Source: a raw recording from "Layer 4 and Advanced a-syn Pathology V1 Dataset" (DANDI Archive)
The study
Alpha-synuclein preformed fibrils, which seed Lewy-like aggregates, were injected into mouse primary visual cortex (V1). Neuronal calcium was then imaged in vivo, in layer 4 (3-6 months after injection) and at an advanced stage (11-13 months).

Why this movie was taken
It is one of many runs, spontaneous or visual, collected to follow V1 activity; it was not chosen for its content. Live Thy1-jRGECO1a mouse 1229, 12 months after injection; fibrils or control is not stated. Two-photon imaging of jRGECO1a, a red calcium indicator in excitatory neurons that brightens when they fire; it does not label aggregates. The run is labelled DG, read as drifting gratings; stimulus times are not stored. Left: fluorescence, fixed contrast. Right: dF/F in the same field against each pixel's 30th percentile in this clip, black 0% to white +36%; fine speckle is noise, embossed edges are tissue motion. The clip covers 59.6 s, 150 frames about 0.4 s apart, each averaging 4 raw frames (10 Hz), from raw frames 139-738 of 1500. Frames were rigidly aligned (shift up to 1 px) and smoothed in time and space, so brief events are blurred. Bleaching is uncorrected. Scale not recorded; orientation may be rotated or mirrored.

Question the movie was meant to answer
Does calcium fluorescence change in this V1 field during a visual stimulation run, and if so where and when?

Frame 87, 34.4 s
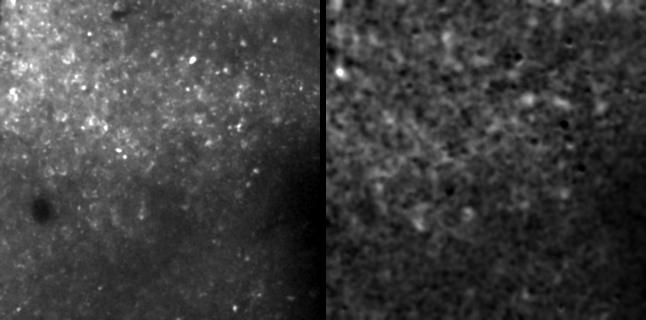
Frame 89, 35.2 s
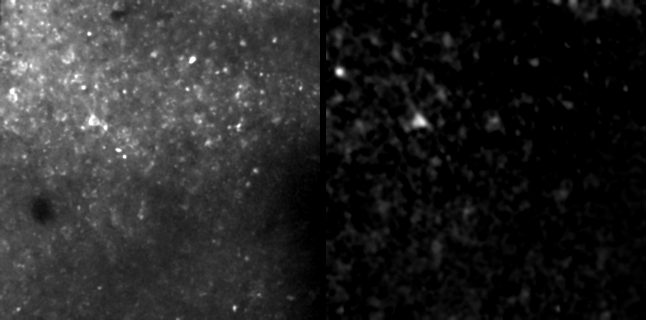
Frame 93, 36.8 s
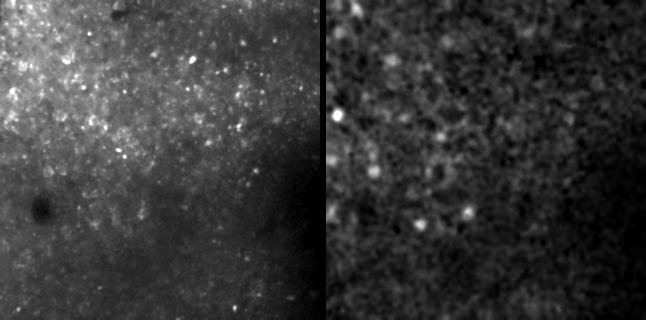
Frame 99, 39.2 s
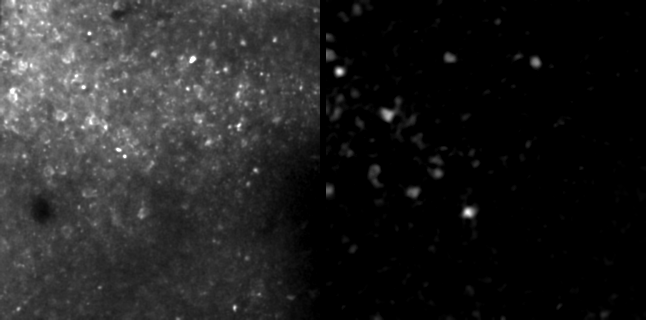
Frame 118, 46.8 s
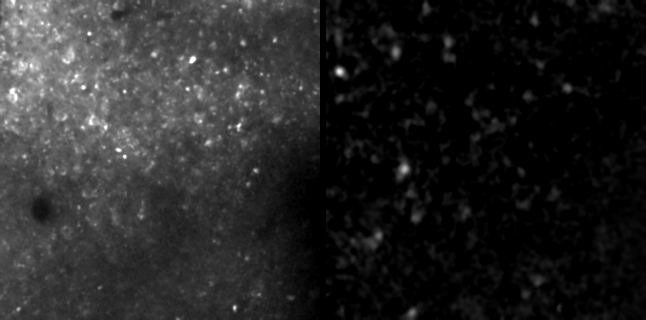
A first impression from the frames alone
Population activity appears to replay about 12 s later, three 4 s cycles apart. Comparing sheet positions, the same cells return about 12 s apart in similar order: a cell near the brightest punctum at 34.0, 45.6 and 57.6 s; the border cell at 34.8-35.2 and 46.8 s; the pyramidal-shaped neuron at 35.2-35.6 and 47.2-47.6 s; a multi-cell group at 38.8 and 50.8 s; and the soma between vessel and centre at 42.4-42.8 and 54.4 s. The notes report only the 4 s beat and call the pyramidal-shaped neuron beatless, yet its 16.8-18.8 and 30.0 s firing is also about 12 s apart. A repeated stretch of grating order, a three-step stimulus cycle or replay of a cortical sequence could do this. These pairs were picked by eye from selected frames, and cells locked to 4 s give some 12 s pairs by chance.

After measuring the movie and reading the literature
Twelve-second cell repeats look stimulus-driven, not ordered replay
In one mouse's visual cortex some cells did fire again 12 s later more often than chance, but not as an ordered replay; a stronger repeat at 32 s, seen in both grating runs of this mouse, suggests a recurring list of stimuli, although no stimulus times exist to prove it.

What cannot be tested comes first: no stimulus times or order are stored, and the clip covers fewer than two 32 s cycles. Nothing below ties a response to a particular grating.

Neurons in primary visual cortex answer particular gratings, so when a grating returns the same cells should fire again. The first reader saw cells return 12 s apart and suggested that population activity replayed.

The returns are real. The border cell fires at 34.8 and 46.8 s and at 38.8 and 50.8 s; the cell below the centre at 42.8 and 54.4 s. In this movie 33 of 138 strong events recur at 12 s, against 15% expected when whole cycles are shuffled for all cells together (p=0.003).

An ordered replay is not there. Of four time pairs based on the reader's list, one (38.8/50.8 s) shares more cells than chance. Over 12 and 24 s windows the similarity at 12 s lag is about zero, where a planted replay mixed in at 30% gives 0.28. In the other grating run of this mouse 12 s recurrence is at chance (17 of 105, p 0.27).

A longer repeat is stronger. At 32 s, eight 4 s steps, 25 of 80 strong events recur here and 13 of 42 in the sister grating run, both 31% against about 15% expected. All six cycle pairs in the main movie exceed background, and the excess survives dropping the best one and regressing out motion, though after both motion regression and correction over lags p is 0.009-0.096. The sister run is weaker: p 0.008-0.131 after correction over lags, 0.026-0.109 after motion regression, and 0.107 without its best pair. A grating run of mouse 1222 does not show it (15 of 157); the other three movies have too few events to say.

The best reading is an eight-step stimulus list, with some steps three apart driving overlapping cells, about 60%. Pseudo-random order with chance returns stays open at about 25%. Residual x movement also repeats at 32 s (0.51), so a behavioural rhythm is not excluded. Averaging four frames and light smoothing blur about a second and could not create cell-specific repeats at 12 or 32 s, but the short excerpt limits every count.

No stimulus order is in the record, and no source paper was found. Tuned responses to eight grating directions in this reporter line are published (PMC6181368); only the lag structure in one mouse is left, and it is an ordinary kind of result. Fibril effects cannot be addressed, since injection status is unknown. The stored stimulus order and all 1500 frames would settle it.

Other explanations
1. Pseudo-random grating order, 12 and 32 s matches being chance returns of the same or a similar grating: about 25%. For: 12 s is absent in the sister run; matches are uneven between pairs; the sister run depends on its best pair. Against: exactly 32.0 s is the peak in both 1229 grating runs.

2. Chance pairing plus 4 s locking and selection by eye as the complete account: about 5%. For: no ordered sequence; population p at 12 s only 0.04-0.10. Against: event-level 12 s p=0.003 with whole cycles permuted, and lags 8 and 16 are low.

3. Slow behavioural, arousal or motion rhythm near 32 s: about 6%. For: 32 s x-shift correlation; the sister run weakens after regression. Against: different cells at different times, shifts under 0.2 px sd, main p32 0.001-0.009 after regression. Behaviour was not recorded.

4. Ordered internal replay: about 2%. Against: windows near zero, no repeat in the sister run.

5. Display, averaging or excerpting artefact: about 2%. Four-frame averaging, 1-2-1 smoothing and a per-pixel baseline blur over about a second and cannot make cell-specific 12 or 32 s repeats; no duplicate frames. But excerpting leaves under two cycles, and projection of out-of-focus light may merge neighbouring cells at a site.

6. Three-step (12 s) stimulus cycle: rejected; 24 s (14/100) and 36 s (9/71) are not raised.

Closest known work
Nearest opened: PMC6181368 (passages), Thy1-jRGECO1a mice, V1, gratings in eight directions, tuned responses over repeated trials. Same indicator line, area and stimulus type; differs in anesthesia, no fibrils, and known stimulus times. What is left as new is only the lag structure (12 and 32 s) of one mouse's unlabelled runs, which is not a new kind of result.

PMC8643497 (opened in passages): fibril-seeded mice, somatosensory cortex, hyperreactivity and higher activity correlations; no grating or repeat analysis in the passages read.

PMC10684504 (opened in passages): spontaneous V1 activity comes to resemble familiar grating responses; no fixed-lag replay in the passages read.

PMC3689151 (abstract only): repeated spike sequences in hippocampal slices, millisecond scale.

PMC10849505 (abstract only): learned sequence timing in mouse V1 after multi-day training.

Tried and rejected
Independent per-cell shuffles break coactivity and gave z up to 7.6 at an arbitrary lag in a spontaneous run, and p about 0 at 12 s in the sister run; replaced by joint permutation of whole cycles. Event-pair counts with independent shuffles: 12 s p 0.011, 0.12, 0.40 at z>3, 4, 5; 32 s 0.000, 0.001, 0.013. Block-maximum similarity was noisier and less specific. The same-phase test was stable over site number and neuropil radius: 32 s p<=0.002 main, <=0.045 sister; 12 s 0.023-0.078 main, 0.67 or more sister. Motion regression: main 12 s p 0.021-0.059, 32 s 0.001-0.009. Four-cycle lag (16 s) p 0.003-0.011 in the 1167 DG run and six-cycle (24 s) p 0.011-0.025 in the 1229 spontaneous run show that uncorrected single-lag p values of 0.01 occur elsewhere. The combined 3, 5, 8, 11-cycle test was post hoc (p 0.003-0.07). Split-half reliability of similarity: main 0.52, sister 0.22, 1222 DG 0.44, 1167 DG 0.16, 1229 spontaneous 0.44.

